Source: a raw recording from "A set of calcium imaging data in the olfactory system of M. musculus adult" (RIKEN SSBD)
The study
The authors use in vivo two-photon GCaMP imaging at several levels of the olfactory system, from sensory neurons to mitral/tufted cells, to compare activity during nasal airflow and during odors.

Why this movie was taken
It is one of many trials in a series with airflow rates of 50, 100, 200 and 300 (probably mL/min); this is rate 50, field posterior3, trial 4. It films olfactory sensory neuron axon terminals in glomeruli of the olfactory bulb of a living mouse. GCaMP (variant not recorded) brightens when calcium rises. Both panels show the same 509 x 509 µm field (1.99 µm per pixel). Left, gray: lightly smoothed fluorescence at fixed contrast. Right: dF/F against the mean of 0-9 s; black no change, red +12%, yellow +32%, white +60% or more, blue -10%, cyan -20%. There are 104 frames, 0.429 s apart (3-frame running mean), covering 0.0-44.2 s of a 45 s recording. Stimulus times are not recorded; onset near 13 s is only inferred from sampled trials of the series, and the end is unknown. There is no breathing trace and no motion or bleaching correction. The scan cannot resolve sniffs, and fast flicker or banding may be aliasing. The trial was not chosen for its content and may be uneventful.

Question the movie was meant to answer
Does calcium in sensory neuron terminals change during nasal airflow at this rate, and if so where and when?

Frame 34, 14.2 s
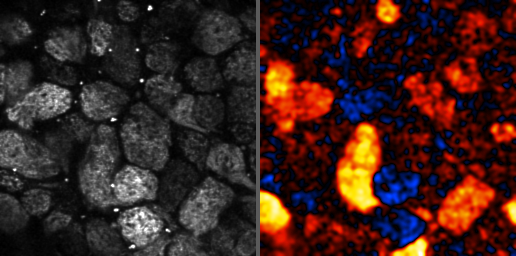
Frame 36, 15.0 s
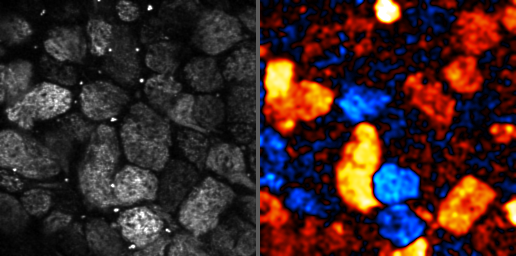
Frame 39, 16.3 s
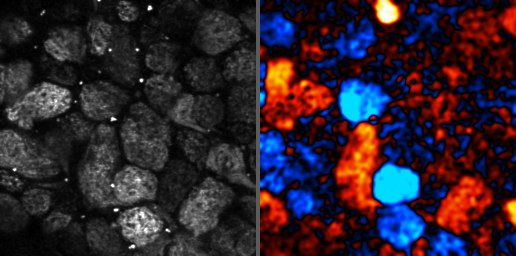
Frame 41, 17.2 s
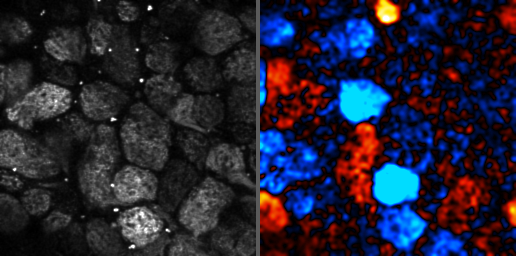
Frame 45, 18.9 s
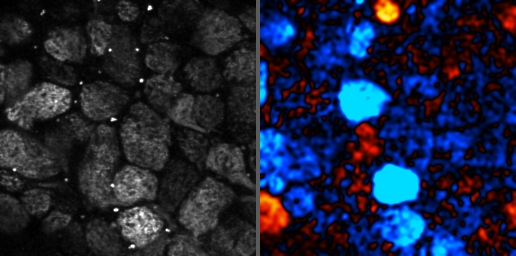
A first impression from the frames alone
Deep presynaptic calcium loss outlasts most visible excitation and keeps growing. Seen: these whole territories fall from 14.2 s, one or two frames after the first rises. They pass the -20% display floor by about 17 s and stay there until about 26 s, although most rises have faded by 18 s. Per the notes, underlying fluorescence reaches about -30% and -27% near 22 s. Established: such a fall needs appreciable resting calcium, probably from ongoing firing. Inference: inhibition driven by the visible responders should relax as they fade, so a lasting loss of the axons' own firing in the nose (receptor antagonism, washout of a tonic ligand, altered breathing, depolarization block) is a serious alternative to slow GABA-B or D2 inhibition. A 30% loss in sensory terminals during weak airflow is the least expected feature of this trial.

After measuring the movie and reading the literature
Airflow dims some smell-nerve endings for seconds
During air flow through one mouse's nose, 8 of 32 measured clusters of smell-nerve endings lost part of their resting calcium signal in all six trials checked, for about as long as the flow seems to last; whether the nose or the brain causes the loss is untested.

The cause of this loss cannot be tested here: there are no cell bodies, blockers, breathing trace or recorded stimulus times, and all movies come from one field of one mouse. What can be tested is the loss itself, and it is real.

Weak airflow briefly excites many glomeruli, but some dim. The one beside the elongated responder (B) and the mid-upper-left one (A) begin to fall near 14.6 s, lose about a third by 17 s and reach -40 and -44% at 22-23 s; the lower bright one (C) loses 18%. On the reader's scale A and B lose nearer 30%. Little is added after 19 s, so 'keeps growing' is weak. Puncta and the bright neighbour D are nearly flat, and texture inside A and B survives, so focus, motion and bleaching do not explain it. Twelve of 32 ROIs dim in this movie and 8 of 32 in all six movies opened, against 2 of 192 ROI-trials passing the -10% threshold before the stimulus.

Does it outlast excitation? Most excitation is gone by 19 s, but two small responders stay about 50-60% above rest. Strongly excited pixels fall, and B recovers, at about 24 s in six of six movies. The simplest inference is that flow runs from about 13.5 to 24 s, excitation adapts, and the loss follows the flow.

The reader's refutation test was whether the loss tracks summed excitation through slow inhibition. In this movie the two models tie. Predicting held-out movies, a slow step beats summed excitation for B in six of six and for A in five of six. A trial with one third of the early excitation loses just as much. That favours loss of the sensory neurons' own activity, but does not establish it. A saturating inhibition fed by one sustained responder predicts B nearly as well. Only B and one other of the eight persistent ROIs ignore rate; five deepen with excitation, as lateral inhibition predicts, and A weakens. At rate 300 the step fails for A, which is only half recovered at 42 s, and excitation predicts C and H better. C also turns up slightly earlier.

I therefore give a nasal origin about 45% for A and B, saturating presynaptic inhibition 38%, and altered breathing 12%. Several mechanisms may coexist. Depolarization block is unlikely because prior rises are at most about 6%.

Tonic, airflow-dependent glomerular calcium is published (PMC13116878), and odor inhibition of sensory neurons is titled in print. What is left as new is the sustained decrease in sensory terminals during airflow. The probable source paper could not be read and may already plot it. This is a solid, repeatable new case of a known kind.

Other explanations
Slow presynaptic (GABA-B/D2) inhibition, saturating at low drive or fed by sustained responders: about 38% for A and B, and the more natural reading for C, H, p, w and ff. For: I-driven fit to B, deepening of five of eight suppressed ROIs, single-trial tie. Against: field-summed excitation fails to predict B in new movies; A weakens as excitation rises, though A's own added excitation could mask inhibition; J-driven fits fail.
Altered breathing or loss of sniff-coupled drive: about 12%. Untestable without a breathing trace; selectivity for some glomeruli does not exclude it.
Depolarization block: about 3%. At 13-16.5 s A rises at most 6.3% (200_4) and B at most 5.8% (50_4, near baseline fluctuation).
Focus, motion, bleaching, hemodynamics or display: about 2%. Stable puncta, preserved texture, flat D, sharp borders and recovery argue against. No calcium-insensitive channel exists for a direct hemodynamic test.

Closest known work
Nearest opened: PMC13116878 (passages read). Same: glomeruli have unequal basal calcium that depends on sensory-neuron firing and nasal airflow; nostril plugging lowers it; it cites airflow responses of sensory axons in about 50% of glomeruli and 'Inhibited-glomeruli' decreases to odor. Differs: plugging rather than added flow, no group change in clean air, signal not restricted to sensory axons. Left as new: sustained decreases in sensory terminals during airflow, in the same 8 of 32 ROIs over six trials and four rates.
PMC7335155 (passages read): antagonism in sensory axons and cell bodies; names GABA-B/D2 as the terminal rival and images cell bodies to avoid it. Differs: mixture suppression of evoked responses.
Inagaki et al. 2020, 'Widespread inhibition, antagonism, and synergy in mouse olfactory sensory neurons in vivo' (not opened; title): by title the closest precedent for nasal-origin inhibition; the title does not mention airflow.
PMC6597857 (passages read): clean-air inhalation suppresses some tufted and mitral cells; output cells, not sensory axons.
PMC8369031 (passages read): review noting presynaptic GABA and dopamine receptors on these axons.
PMC12506969 (passages read): airflow discrimination by mice and bulb inhibitory circuits.
PMC13684750 (passages read; odor metabolism) and PMC10904487 (no match): not directly relevant. PMC6596515 (Wu 2017, airflow patterns), PMC4299258 and PMC7443284: not available.

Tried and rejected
Focus, motion and bleaching: rejected. Field-summed excitation through slow linear or saturating filters: fails for B in 6 of 6 held-out movies and for A in 5 of 6, but wins for A in 300_4 and for C and H in 300_4. Drive from J: rejected; drive from I: not rejected for B. Loss continuing to deepen after the presumed flow: not seen for B. Exact depth calibration between panels: failed. My earlier claims that excitation-driven inhibition was refuted and that all losses are flow-locked were too strong and are withdrawn. The movie limit left 50_3 and 100_2 unopened.

